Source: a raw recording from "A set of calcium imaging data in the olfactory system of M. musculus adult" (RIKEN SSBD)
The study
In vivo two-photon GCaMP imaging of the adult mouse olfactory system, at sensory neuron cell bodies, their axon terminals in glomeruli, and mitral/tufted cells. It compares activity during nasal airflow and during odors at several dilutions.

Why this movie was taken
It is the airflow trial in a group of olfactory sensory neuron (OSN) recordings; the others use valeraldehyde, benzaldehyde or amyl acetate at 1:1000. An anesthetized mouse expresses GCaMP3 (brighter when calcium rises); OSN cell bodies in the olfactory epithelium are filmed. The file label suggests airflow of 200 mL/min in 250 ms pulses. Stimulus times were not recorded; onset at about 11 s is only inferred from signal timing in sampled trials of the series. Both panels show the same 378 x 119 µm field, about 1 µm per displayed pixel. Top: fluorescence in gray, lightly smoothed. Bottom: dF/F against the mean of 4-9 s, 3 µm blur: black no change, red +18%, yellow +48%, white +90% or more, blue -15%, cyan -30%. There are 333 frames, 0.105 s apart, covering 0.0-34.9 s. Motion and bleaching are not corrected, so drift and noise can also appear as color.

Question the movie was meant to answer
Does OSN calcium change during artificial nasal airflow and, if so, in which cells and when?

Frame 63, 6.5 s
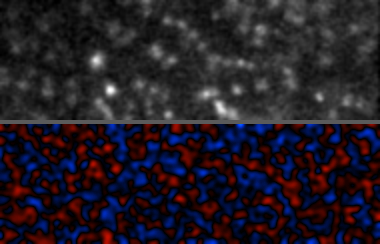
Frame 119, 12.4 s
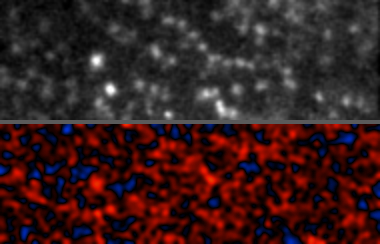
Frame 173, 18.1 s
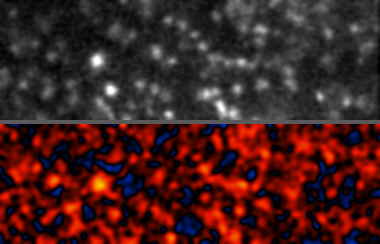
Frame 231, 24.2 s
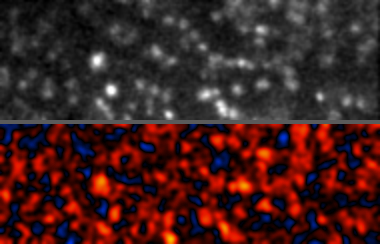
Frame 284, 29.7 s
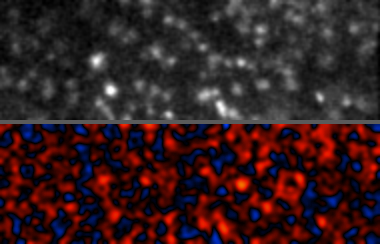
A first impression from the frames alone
Two neurons under the same airflow turn over at different times: one before the last pulse, one after it. The kymograph through the upper bright soma shows a near-steady climb to a maximum around 19 s, then decline. Its earlier measured peak was about +39% at 19.3 s, roughly 1 s before the pulse steps end near 20.4 s. The central-row soma is only moderate at 18-20 s and is strongest in the sheets at about 21.9-23.9 s (measured peak about 21.5 s), when the upper cell is already falling. It is still conspicuous at 25.9 and 31.9 s. Shared focus drift, bleaching or lamp change should not reorder two cells in this way. Inference: the upper cell may adapt during stimulation, while the central cell has a long-lasting transduction tail, lingering ligand, or an off-type component. The central cell was also the strong valeraldehyde responder in the earlier notes, so a trace odorant clearing slowly from mucus could explain its late peak, with a more mechanical, faster-ending drive in the upper cell. One trial with noisy somata keeps this tentative.

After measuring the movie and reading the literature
Two neurons peak three seconds apart, cause unclear
In one airflow recording, one smell-sensing nerve cell peaks about three seconds after another, but the earlier cell's turn partly follows an instant brightness change tied to the air pulses, and no second airflow trial is available to show that the late peak of the other belongs to the cell.

No repeat airflow trial, altered pulse train or focus measurement exists, so the cause of this timing difference cannot be established.

What is seen: under the same air pulses, one bright olfactory sensory neuron peaks at about 19.1 s and another at about 22.1 s, with separate bootstrap intervals that survive registration, neuropil subtraction and changes of ROI, smoothing and frame subset. Pulses end near 20.3 s. These two lie at the ends of a spread: before correction 12 of 63 responding cells peak clearly before the last pulse and 12 of 63 clearly after it.

The early cell should not be read as adapting. At the first pulse it brightens by a third in one frame and loses more than half of that within two frames of the pulse's end. Only 8 of 73 somata fall this way, but cell-free pixels brighten too, from a scan line part-way down one frame. Such speed is unlikely for GCaMP3 (inference), so moved tissue or changed light collection is the likelier source; which one is untested. When the pulses stop, the same cell drops by 0.087, more than any of 11 sham steps. With each cell's own step removed, the gap falls from 3.05 s to 2.0 s (-0.5 to 3.5), positive in 93% of resamples, and 0 of 63 cells remain clearly early and 3 of 63 clearly late.

Several results go against making artefact the whole story. Step size does not follow pulse-locked brightness across the other cells, and a correction predicted from them leaves the order intact. The early cell's between-pulse frames still peak at 18.9 s. The late cell's step is no larger than its sham steps, so its late peak is not explained that way. Own-step removal costs power and may delete real calcium.

The late cell also starts late and decays more slowly after airflow than after odours (12.8 s against about 8 s; odour values near the colour clip). Slow drift is a rival, since lateral shift is greatest at 22.0 s, yet close neighbours peak at 20.2 and 20.6 s.

Processing: this is a single plane, not a projection. Smoothing and dF/F scaling would not reorder peaks. The record says most strips were scanned near 28 Hz and the movie has 9.5 frames/s, so frames may be averaged or skipped; that could blunt pulse-locked changes but not create a 3 s gap. Uncorrected motion could shift peaks.

Nearest opened work, PMC9354957, reports varied waveform and latency among 410 somata with odour. New here is only the pulsed-airflow case, in one trial.

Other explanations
1. Genuine kinetic difference, central having slow or continuing drive after airflow (about 45%, compatible with (a)). For: late onset; late peak survives every correction in its point estimate; airflow half-decay from 21.5 s is 12.8 s against 8.3 and 7.8 s after odours; fitted drive end 21.8 s (90% 21.3-22.5). Against: one trial; the colour scale clips near +90%, so the odour decays are approximate.
2. Slow focal drift produces central's late peak (about 30%). For: x drift is greatest (0.56 px) at 22.0 s; peak time correlates with x position, r = 0.39. Against: 0 of 73 cells dim, near neighbours (63,227) and (65,250) peak at 20.2 and 20.6 s, and a fit of population plus in-plane shift leaves +0.062 at 21-24 s.
3. Odorant clearing slowly from mucus (about 15%, inside rival 1). For: central responds strongly to valeraldehyde and amyl acetate. Against: it peaks earlier with those odours; not tested directly.
4. Adaptation of upper during flow (about 15%). For: trough-only peak 18.9 s, the population-predicted correction. Against: abrupt fall 0.37 to 0.28 at pulse end, then plateau.
5. Irregular bursts in central (about 10%): bumps near 19, 22, 26 and 31 s; its sham steps are large. No such bursts before airflow.
6. Peak-picking noise: rejected.

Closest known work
Nearest: PMC9354957 (opened, passages). GCaMP3 OSN somata in an anesthetized mouse, 410 cells whose waveform and latency varied, sorted by time to peak. Same: cell-to-cell spread in peak time. Differs: 60 s methyl tiglate, free breathing. Left as new here: such a spread under pulsed airflow, with one cell apparently peaking after the last pulse, in one trial.
PMC13116878 (opened, passages): glomerular basal activity partly airflow-driven; cites airflow responses in about 50% of glomeruli. Amplitudes, not turnover times.
PMC7335155 (opened, passages): OSN somata with odour mixtures; not airflow kinetics.
PMC13066794 (not opened; abstract): ON and OFF ensembles in mouse bulb after odour.

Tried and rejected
Noise, ROI, smoothing, frame parity and neuropil as causes of the order. In-plane motion alone. Shared population signal plus shift for central. A single displacement mechanism for both cells: my first draft leaned on the two being opposite extremes, but central's step is within its sham range and other cells do not show the relation, so this is withdrawn. A check's step removal left central uncorrected by design; checks replace it.

